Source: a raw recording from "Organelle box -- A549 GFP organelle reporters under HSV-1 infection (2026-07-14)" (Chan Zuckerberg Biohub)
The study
Live A549 human lung adenocarcinoma cells, each well carrying one GFP-tagged organelle marker, are left uninfected or given mCherry-tagged herpes simplex virus 1 (HSV-1) at MOI 3 and imaged on a spinning-disk confocal. For this marker there are 32 infected fields (wells C6, D6) and 17 uninfected fields (A6, B6).

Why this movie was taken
It is one field of a systematic collection, not chosen for what it shows. This well received virus. Top left: GFP-tagged ATP1B3, a plasma membrane marker, as a maximum projection that may not span the cells' whole depth. Top right: label-free phase, one plane. Bottom left: the virus's mCherry, which fills infected cells, one plane. Bottom right: Hoechst (DNA), one plane. There are six frames, at 0, 3, 6, 9, 12 and 15 h after virus addition; 0.351 µm per pixel. Cells can move, divide or detach unseen between frames. Fluorescence is shown at fixed contrast with gamma 0.7, and the brightest parts can saturate. Bleaching, drift and focus are uncorrected. Fields of one well may overlap and are not independent replicates.

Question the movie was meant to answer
Do the ATP1B3 signal, cell shape, nuclei and viral mCherry change over 15 h after virus is added, and if so when and in which cells?

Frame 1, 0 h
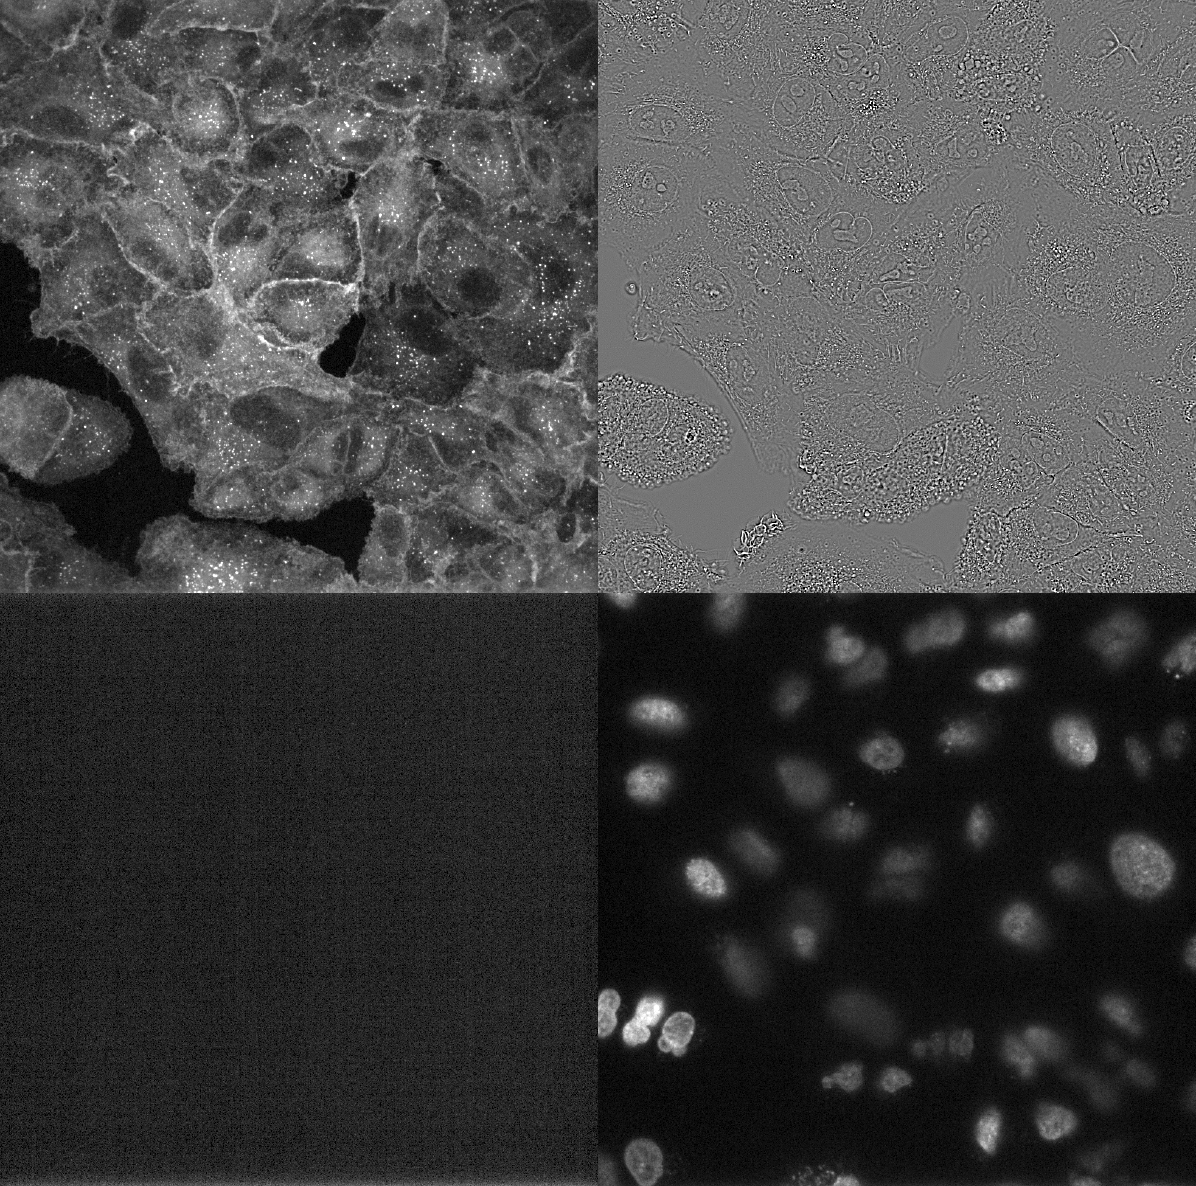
These A549 lung carcinoma cells form a nearly continuous epithelial sheet, and each one depends on the Na⁺/K⁺-ATPase to hold its ion gradients, volume and membrane potential. ATP1B3 is a β subunit of that pump. Such subunits generally help the catalytic α subunit fold, leave the ER and reach the surface, so the tag reports both the plasma membrane and the traffic to and from it.

Here ATP1B3 outlines many cell-cell contacts, brightest where neighbours press together or overlap, and covers the thin, ruffled margins facing open gaps. Scattered bright puncta, often near nuclei, are probably endosomes, lysosomes or secretory carriers; one marker cannot separate them.

HSV-1 normally delivers its DNA to the nucleus, takes over transcription and builds replication compartments there, and its glycoproteins travel through the host's membrane system. At MOI 3, about 95% of cells would be infected if particles landed randomly on equally susceptible cells.

At 0 h no cell shows mCherry above background, as expected before viral gene expression. Cells are spread and attached, with mostly oval nuclei. Several nuclei, notably in the small island beside the gap, are already lobed or fragmented, and some cells are already granular in phase, so those features cannot later be credited to the virus.

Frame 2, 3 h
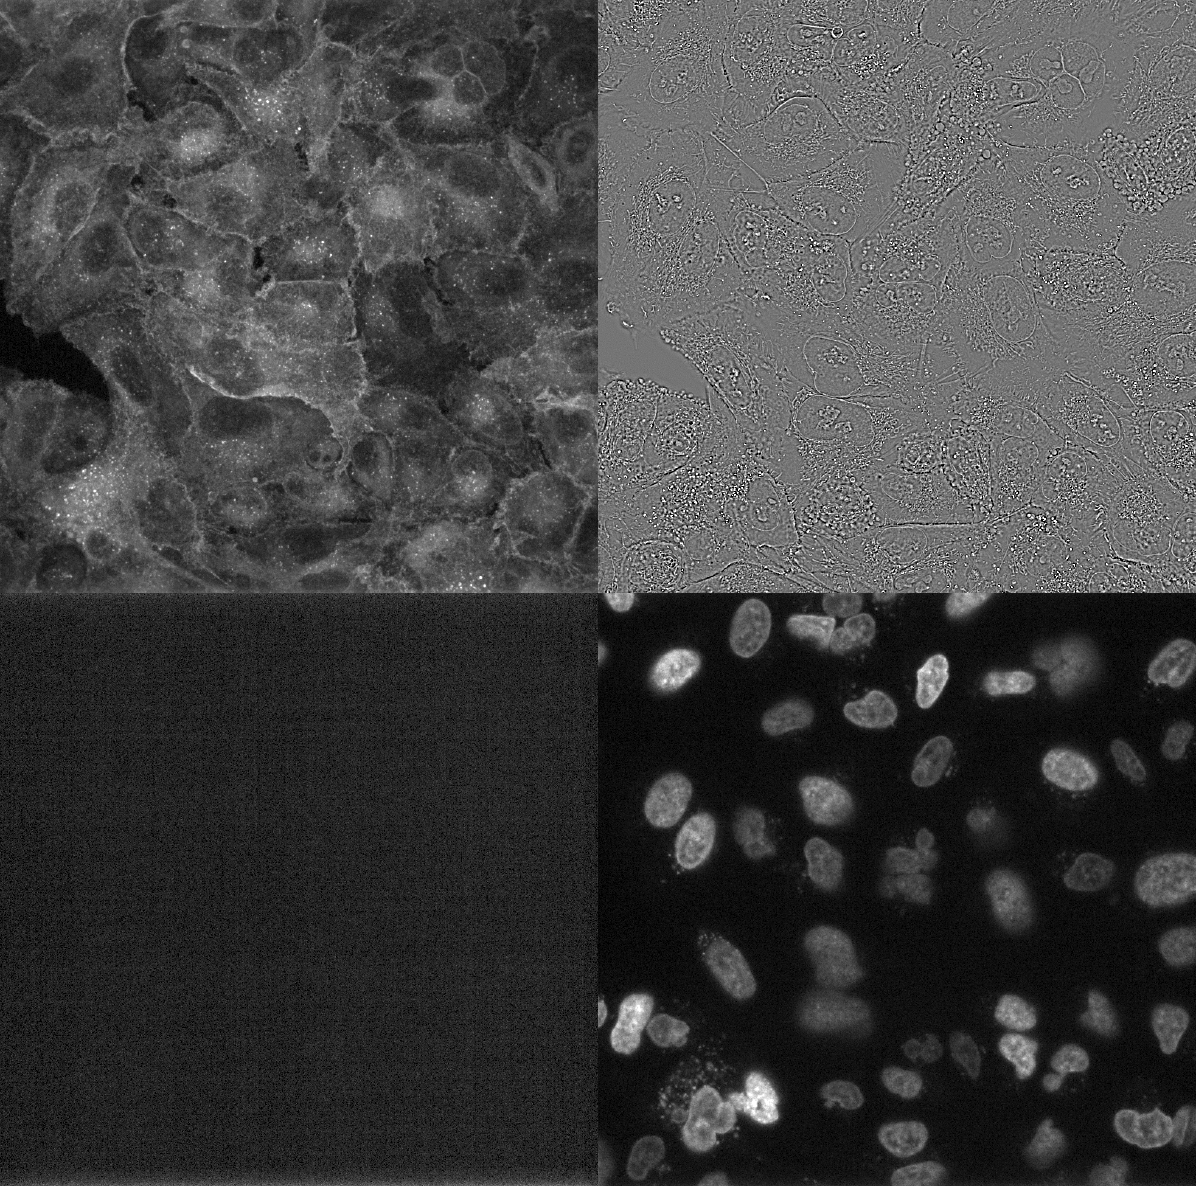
The sheet is still behaving like a motile, uninfected-looking epithelium, with its cells crawling and spreading into free space. Neighbours have covered most of the gap, reaching the formerly isolated island and leaving a small opening beside it. Closure this complete within 3 h probably reflects migration and lamellipodial spreading more than division, and two of three uninfected fields close about half of their open area over the same interval.

No cell shows mCherry above background. Herpesvirus immediate-early transcription can begin within this time in other work, so infection may be under way before enough reporter accumulates to detect.

ATP1B3 still marks contacts and free edges but is nearly a fifth dimmer, and its bright puncta have roughly halved. Uninfected cells lose puncta too, by about half in two of three fields, and dim by 2–10%, so most of this early change is probably shared by all wells, through spreading, focus or settling after handling, and is not evidence of viral pump loss. One cell now near the gap is rich in puncta and has extranuclear Hoechst specks in the same region; a similar pairing at the lower edge at 0 h suggests it may have migrated. The specks may be endolysosomal dye or DNA.

Nuclei look crisper, mainly through focus, and several remain lobed.

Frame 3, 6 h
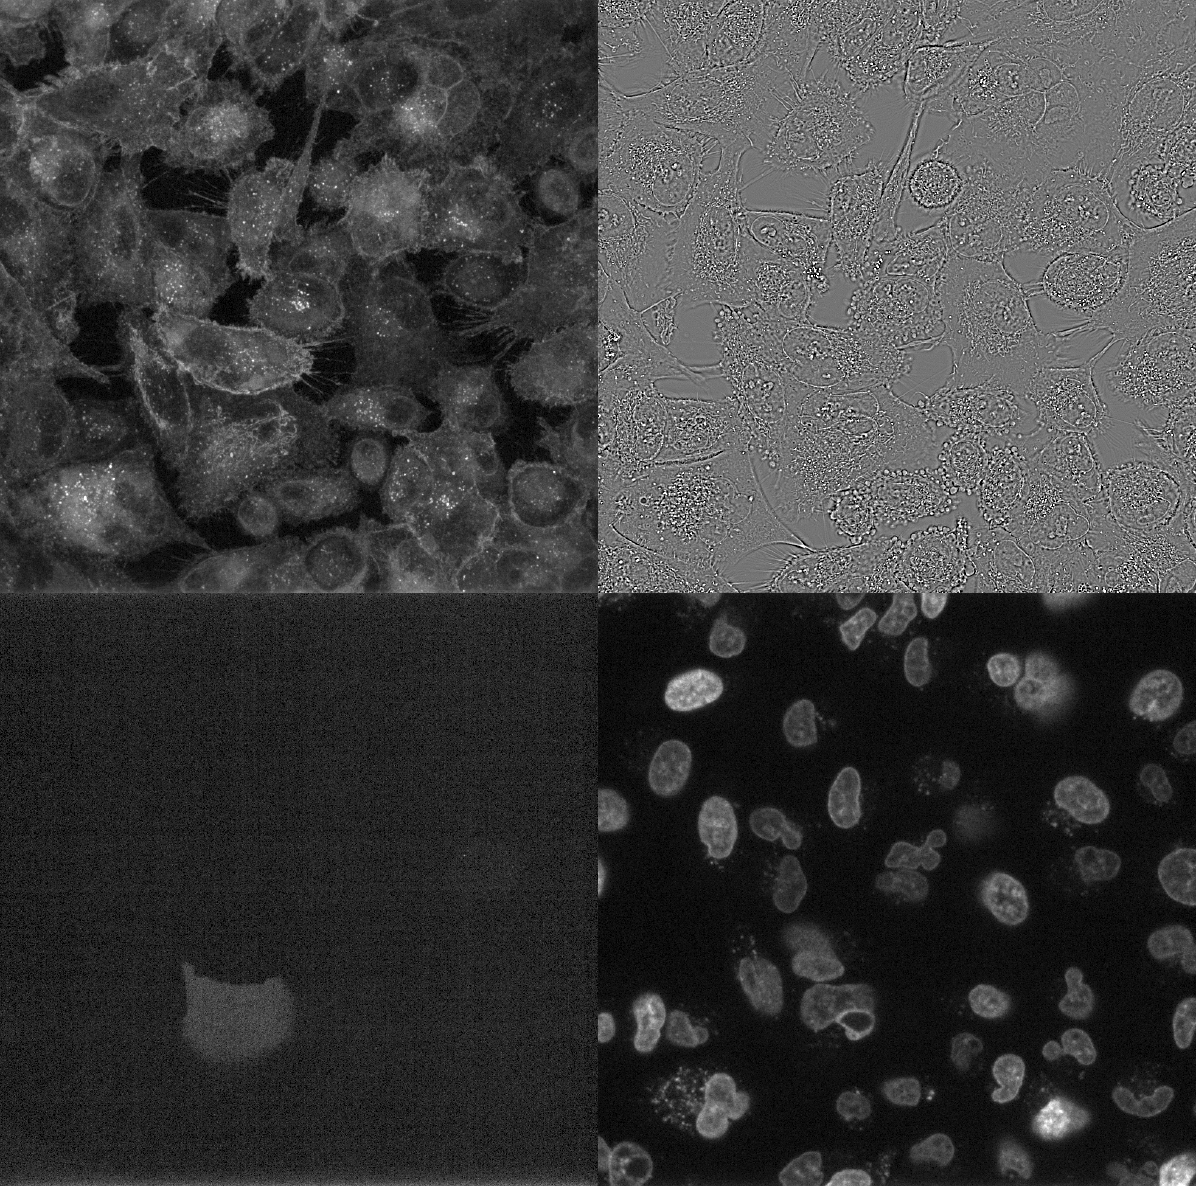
The sheet is now coming apart, as cells contract and lose contact with their neighbours. ATP1B3 still coats their margins and the fine retraction fibres spanning new gaps, so the membrane stays anchored where cell bodies have withdrawn. Actomyosin contraction and weakened adhesion probably drive this, reversing the spreading seen at 3 h. One fully rounded cell lacks condensed chromosomes, arguing against mitosis.

Viral mCherry is clear, though weak, in one broadly spread cell, and just detectable in a second, already contracted one. The spread cell's nucleus has a sharply rimmed, Hoechst-poor cavity: possibly an invagination or vacuole, or a viral replication compartment, but its blurred nucleus at 3 h prevents timing its onset.

Retraction is therefore much more widespread than detectable reporter. Uninfected sheets on the same schedule stay cohesive and keep filling their gaps, so routine imaging stress is an unlikely cause; early infection with lagging mCherry, or another effect of the inoculum, fits better. In other cells HSV-1 lowers transcription of many integrin-adhesion and matrix genes within 8 h [PMC7925104], a plausible but untested route here.

Chromatin is also shifting: in about a fifth of nuclei Hoechst is now clearly stronger at the rim than inside, which uninfected nuclei rarely show, so host DNA may be moving outward before most cells report, although focus contributes. ATP1B3 over the cells has fallen to about 60% of its 0 h level, against about 80–90% in uninfected fields, while puncta stand out in several cells, perhaps because thicker cells crowd their vesicles.

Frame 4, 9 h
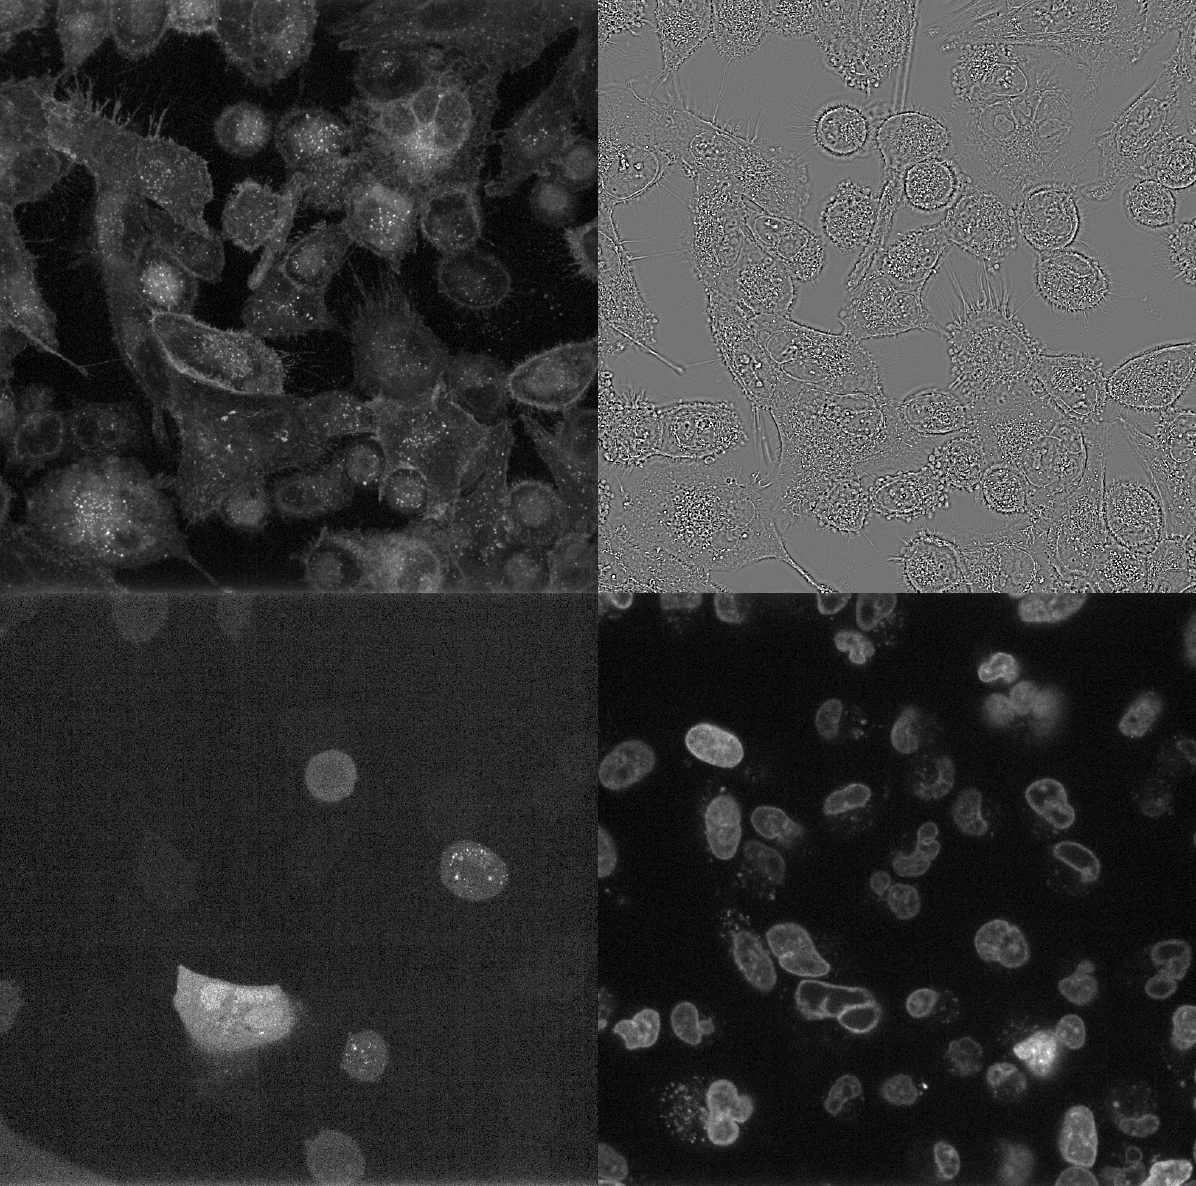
Infection has become overt in several cells. In the first mCherry-positive cell the reporter has risen nearly fourfold and is most concentrated over its nucleus, where chromatin now forms a bright rim and a partition around two Hoechst-poor chambers. Expanding viral replication compartments probably pushed host DNA outward, as known for HSV-1 [PMC6832731]; this favours that reading of the 6 h cavity, though an invagination could still explain the partition.

At least four more cells now express mCherry clearly, mostly rounded ones, and a few others do faintly. They include the cell already round but without clear mCherry at 6 h, supporting lagging reporter for at least that cell. The contracted cell just detectable at 6 h now has a hollowed nucleus and mCherry puncta, possibly viral assemblies or endolysosomes. Its rounded neighbour has marginated chromatin while its mCherry is only just detectable.

Contacts keep failing and about a sixth of the field is bare. Many retracted cells remain mCherry-negative, yet uninfected sheets are nearly or fully closed by now, so exposure to virus probably underlies the retraction even where the reporter is silent.

ATP1B3 persists around rounded cells and on retraction fibres, but its signal over the cells is now less than half its 0 h level, against nearly four-fifths in uninfected fields. Bleaching alone cannot explain that gap. Host shutoff, internalisation, or rounded cells rising beyond the projected depth could, and cells with and without mCherry have dimmed alike.

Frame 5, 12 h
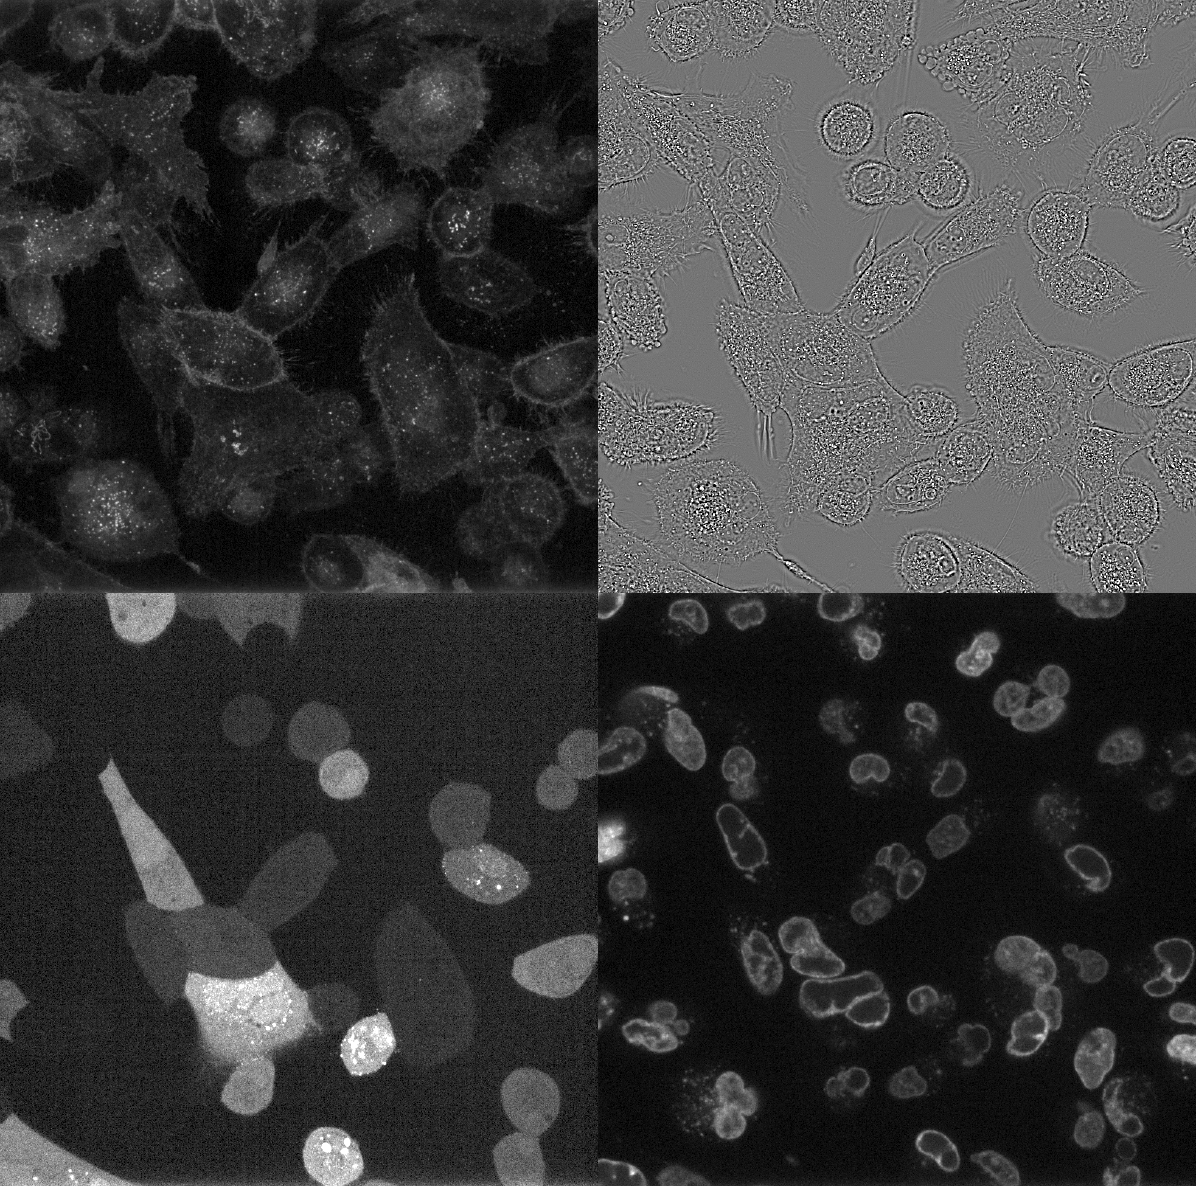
Viral gene expression has now spread to about half the cells but at very unequal levels, probably reflecting cell-to-cell differences in genome dose, cell state and start time more than one synchronous wave; onset spread over several hours is known for HSV-1 at similar MOI [PMC5671993]. An elongated cell, probably the rounded one that was only faintly positive at 9 h, is now strongly positive, with its chromatin pressed into a thin rim around a Hoechst-poor interior. The round cell with marginated chromatin noted at 9 h has brightened from barely detectable to clear. Another cell, already round but mCherry-negative at 9 h, is now faintly positive, so there rounding came before detectable reporter.

In the most advanced cells, mCherry gathers into puncta and larger bodies, some near the nucleus. These could be viral assembly compartments, aggregates or endolysosomes.

Not every cell follows: two large cells with multilobed nuclei stay spread and mCherry-negative, and one broad, weakly positive cell encloses several nuclei, so it may be multinucleate, fused, or lying over neighbours. Retraction is therefore not uniform.

ATP1B3 still marks margins, though its signal over the cells is about 30% of the 0 h level. Uninfected fields keep about 80% or more, so bleaching cannot account for most of the loss; it is as deep in mCherry-negative cells as in positive ones. In the first positive cell its puncta have clustered near the nucleus, possibly altered trafficking.

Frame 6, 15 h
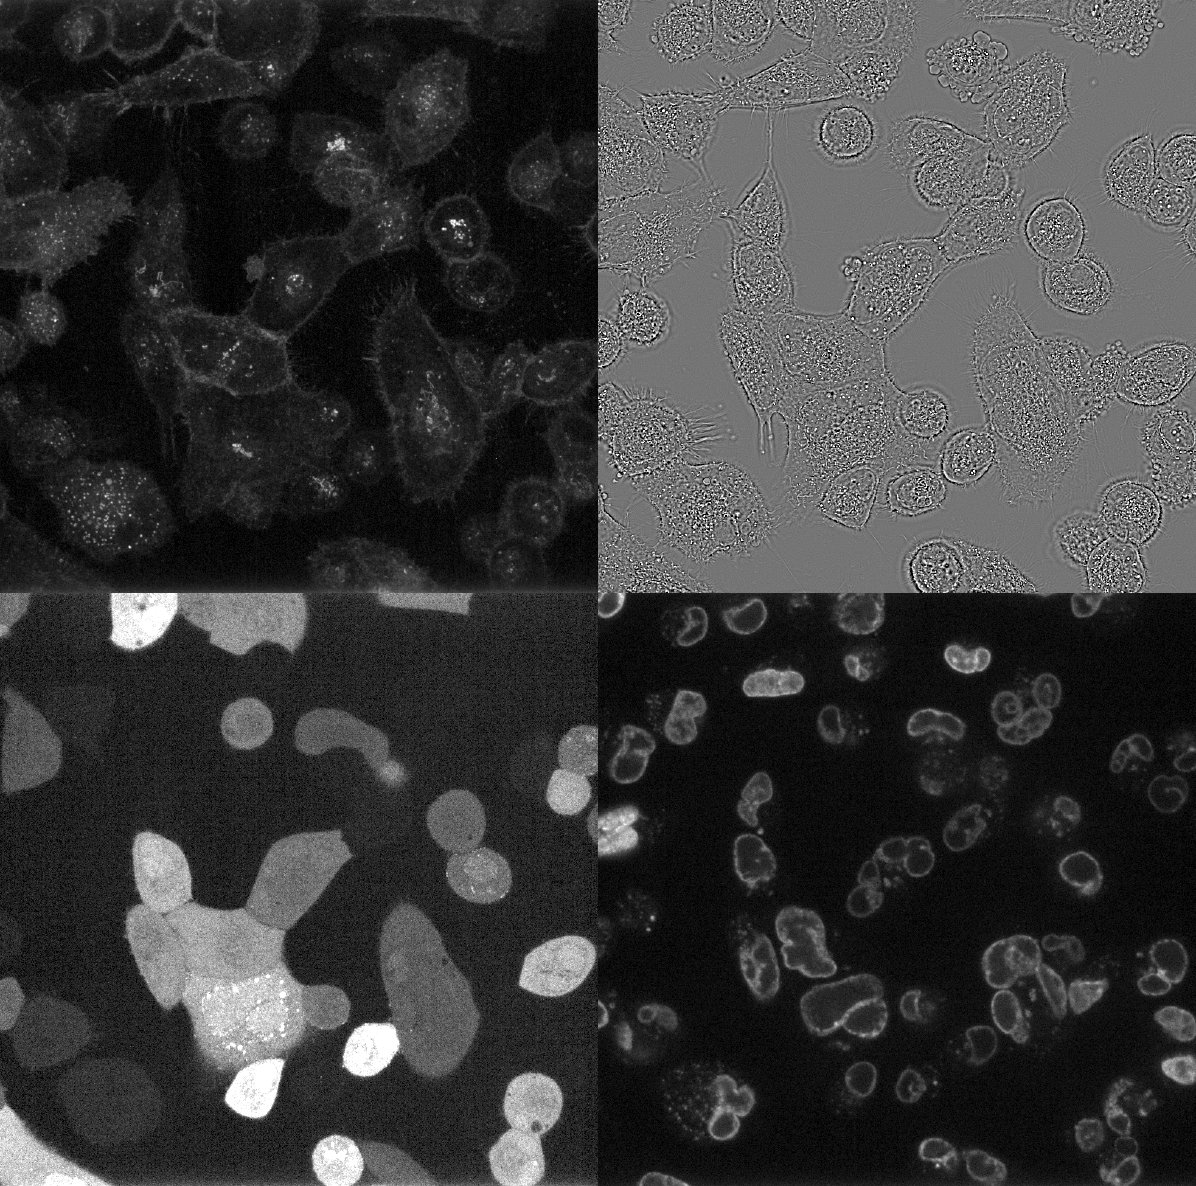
Infection is still advancing, and the later-starting cells are catching up: about three-quarters of nuclei now lie in mCherry-positive cells. mCherry has risen roughly fourfold in cells bordering the first positive one, while that cell has gained less than a fifth and may be near a plateau. The neighbour directly above it, only partly cleared at 12 h, now has a hollowed nucleus with chromatin at the rim, consistent with an expanding replication compartment. Rimmed chromatin is now the rule across the field, whereas few uninfected nuclei show it. The elongated cell has shortened into a compact oval, so its cytoskeleton is still retracting.

Inside several mCherry-positive cells, ATP1B3 has gathered into bright clusters beside the nucleus, or among the several nuclei of the broad cell. Bleaching cannot create such clusters, so trafficking has probably changed, with recycling or secretory membranes collecting near the centrosome. HSV-1 takes its envelope from recycling endocytic membranes in other work [PMC8262985], but rounding could also crowd them, and one cell without clear mCherry shows a similar cluster. Margins stay labelled, yet the signal over the cells is below a quarter of its 0 h level, against 70–85% in uninfected fields, so the tagged pump is probably depleted or partly out of the imaged depth.

The large, spread lower cell with a multilobed nucleus is now faintly positive, with its puncta still dispersed. Other cells remain mCherry-negative: one stretches across a gap, while another blebs around a compact nucleus, so stress or death need not track the reporter.

